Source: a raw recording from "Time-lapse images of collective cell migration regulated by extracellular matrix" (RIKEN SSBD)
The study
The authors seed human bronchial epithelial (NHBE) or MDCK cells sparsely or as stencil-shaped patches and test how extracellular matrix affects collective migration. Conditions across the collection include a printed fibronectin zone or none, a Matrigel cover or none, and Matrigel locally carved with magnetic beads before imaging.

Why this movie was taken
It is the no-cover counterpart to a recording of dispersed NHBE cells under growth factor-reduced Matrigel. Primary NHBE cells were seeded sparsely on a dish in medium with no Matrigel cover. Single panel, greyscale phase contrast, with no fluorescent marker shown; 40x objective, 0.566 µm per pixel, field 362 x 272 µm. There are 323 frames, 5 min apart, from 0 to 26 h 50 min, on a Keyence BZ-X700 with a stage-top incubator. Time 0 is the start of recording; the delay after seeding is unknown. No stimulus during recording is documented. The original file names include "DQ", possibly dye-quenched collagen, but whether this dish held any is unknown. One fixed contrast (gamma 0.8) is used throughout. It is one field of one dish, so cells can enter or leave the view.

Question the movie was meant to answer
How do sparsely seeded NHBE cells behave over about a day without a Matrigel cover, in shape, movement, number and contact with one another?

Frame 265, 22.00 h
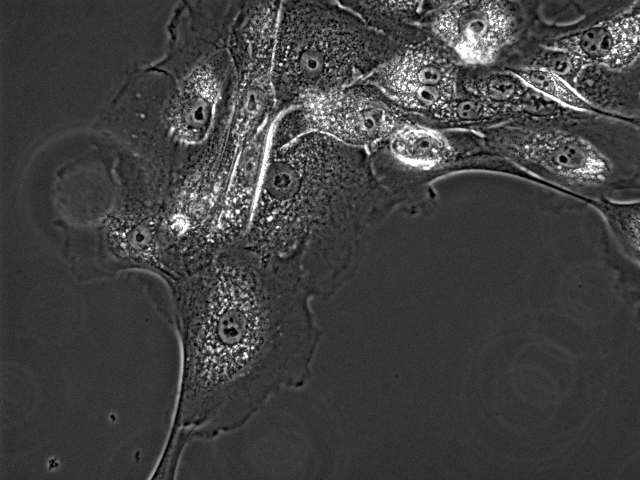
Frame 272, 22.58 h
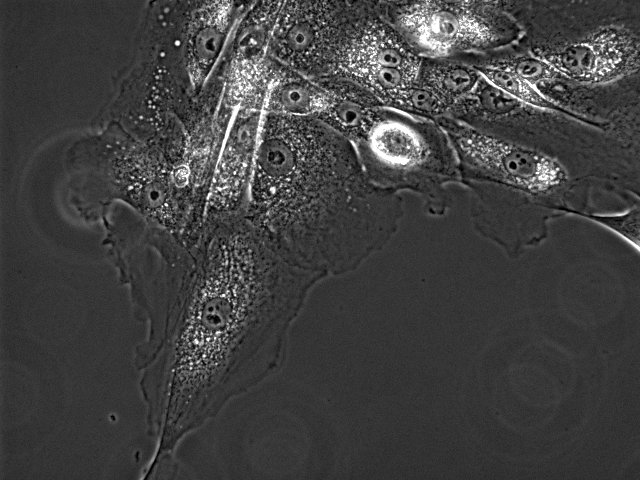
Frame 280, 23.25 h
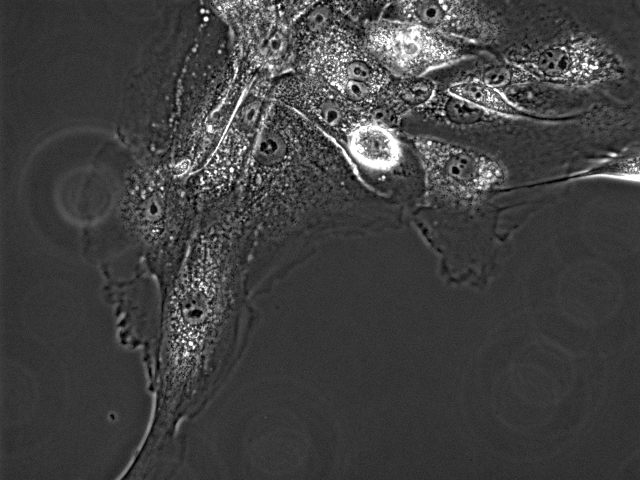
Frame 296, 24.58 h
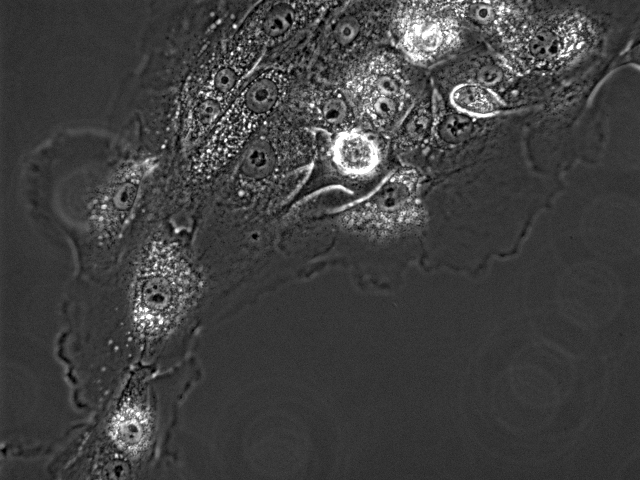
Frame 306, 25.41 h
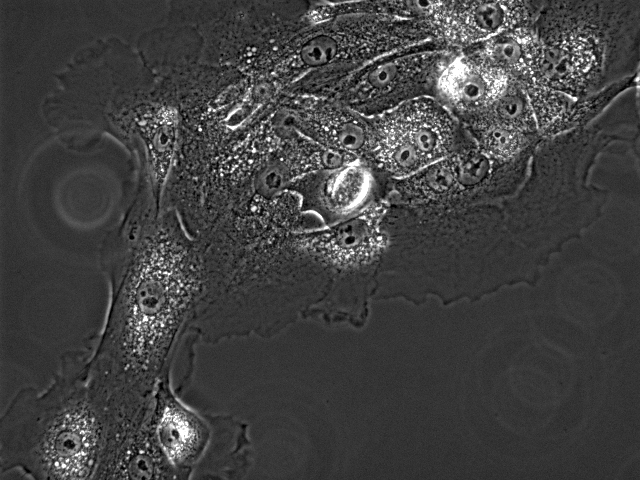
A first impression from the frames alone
A cell balls up for hours under crowding, keeps a thin skirt of lamella, then settles back without dividing or leaving the sheet. Frames: the oval cell at 22.00 h is almost spherical by 23.25-24.58 h. It then elongates, and by 26.83 h has lost much of its halo and shows a clear nucleus. A thin, granule-free, bright-bordered zone surrounds it through much of this (23.00-25.41 h), which looks like its own lamella still attached. An interphase-like nucleus is visible at 23.00 h. Known: crowding can drive live-cell extrusion in other epithelia. Inference: this may be an extrusion that began and was reversed when the centre decompressed after about 23.66 h. Slow mitotic arrest with slippage, or transient blebbing and detachment, would be alternatives.

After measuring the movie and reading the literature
A cell balls up briefly, then flattens again
One human airway cell near the edge of a loose cell sheet drew its body into a bright ball for about two and a half hours, kept a thin skirt on the dish, and flattened again without dividing or leaving; why it did so was not tested, and the crowding measured around it was not exceptional.

First, what cannot be tested here: there are no z-stacks, membrane or chromosome labels, or inhibitors, so cell height, skirt ownership and cause are inferred or open. This is one cell in one movie.

What is seen is solid. A bronchial cell near the free edge of the sheet draws its body into a ball whose bright halo is closed from about 22.6 to 25.1 h, then opens as the body becomes an oval with less halo by 26.8 h. Saturated area rises from 83-130 um2 to 268 um2 and falls to about 80. No frame is duplicated and the background is constant.

The cell does not divide. A nucleolus is clear until about frame 280, at 288 and 302, and at the end; granules hide it in most frames between. A division in the Matrigel-covered movie gives two daughters within 20 min of rounding. The thin skirt has a border that travels with the ball and granules run into it, so it is probably the cell's own. Its outline shrinks from about 1,990 to 930 um2 (hand traced).

The crowding-and-release story is not supported. Surrounding texture does converge as the cell rounds, but 5 of 47 control discs elsewhere in the sheet converge as much, and before and after that window the target matches its controls until about 26 h. Mild relative expansion then appears, the sign the story predicts, but about an hour after the halo began to open. Neighbouring nuclei do not thin out, and bare dish lies 28-57 um away up to frame 298. The cell was probably bright hours earlier as well.

One comparison weakens the need for crowding: in the first frames of this movie a cell on open dish already has a brighter ball within a broad skirt, before it touches anything. But its rounding was not recorded, it may still have been spreading after seeding, and it flattened unevenly only after contact. It shows that the shape can exist uncrowded, not that lone cells ball up and flatten by themselves. The cover movie offers only a loose parallel, a skirtless ball that elongates undivided.

I favour an ordinary reversible change of cell height, with squeezing by neighbours a live alternative that these images cannot separate. The source paper, in the passages read, describes only congregation and joint meandering. The nearest opened result is retention and reintegration of rounded cells in mutant zebrafish epidermis; related are MDCK cells that rarely brighten without extruding and HeLa interphase rounding. What remains new is a single anecdote in primary human airway cells.

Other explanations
A. Crowding-started extrusion, reversed on decompression: ~12%. Test run with drifting control discs. Frames 272-282: target summed divergence -0.331, controls -0.106 +/- 0.126 (SD), and 5 of 47 controls were as convergent or more; so the convergence is real but not exceptional. 262-272, 282-292, 292-302: target -0.083, -0.094, -0.133, near control means (-0.039, -0.102, -0.120). 302-312: -0.038 against -0.029. 312-322: +0.041 against -0.130, with 51 of 59 controls lower. So a mild relative expansion, the sign the first reader expected, does appear, but ~1 h after the halo began to open; none precedes the start of flattening. Overlapping control discs are not independent. Neighbour nuclei within 48 um, by eye: ~5 (262, 268), 6 (284, 296), 6-8 (306), 6-7 (314, 323). Bare dish 28-57 um from the cell at 262-298. Convergence of granules need not be cell crowding.
B. Neighbours squeeze or climb on the cell and raise its body, no extrusion programme: ~18%. Fits the shrinking skirt and the close timing of convergence; not distinguishable from ordinary fluctuation here.
C. Mitotic arrest with slippage: ~4%. Against: nucleolus at 288 and 302. One cover-movie division for contrast: granular interior with no nucleolus once round at 275, two daughters by 279. Nucleus hidden in most frames 289-300.
D. Loose cell lying on top, skirt belonging to neighbours: ~5%. Against: border travels with the ball, granules run from ball into skirt; not excluded without a label.
E. Early death: ~1%; no fragmentation, flattens.

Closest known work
NEAREST: PMC8496789 (opened, search passages): rounded zebrafish periderm cells in myosin Vb mutants are mostly retained and reintegrated rather than extruded; it also calls transient rounding common in epithelia. Same: rounds, stays, flattens. Differs: in vivo, mutant, trafficking defect, Grhl3/E-cadherin. Left as new here: only one anecdotal case in cultured primary human bronchial cells with a visible skirt, no cause.
PMC12571905 (opened, search passages): MDCK junctions brighten ~6.5 min before crowding extrusion through water loss; very few (8 of 750) shrink without extruding. Differs: dense sheet, minutes, junction brightness rather than a ball.
PMC10165398 (opened, search passages): interphase cells round after partial loss of adhesion and can respread. Differs: HeLa, enzyme-induced, retraction fibres rather than a broad lamella.
PMC11378474 and PMC7349681 (not opened; listings only): reviews of crowding and extrusion.

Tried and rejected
First version of this report said a lone Matrigel cell rounds "with a visible nucleolus"; at closer range the dark centre is only the unsaturated interior, and the cell is contact-free only at frames 19-24, so that support is withdrawn. It also said lone cells flatten unaided; the frame-1 cell flattened after contact, so that is withdrawn. The convergence contrast -0.33 against -0.12 lacked an error bar; a check shows 5 of 47 controls match it.
Ring segmentation outside the closed-ring period fails. First tracker errored, replaced by hand anchors plus local refinement; the automatic centre drifts by a few um in some frames. Round-body search: the third main-movie hit (282-290) is a bright granular cell without a closed ring; cover hit 299-320 is a flat granular cell; cover hit 160-168 is a thick mass of touching cells, not a clean case.

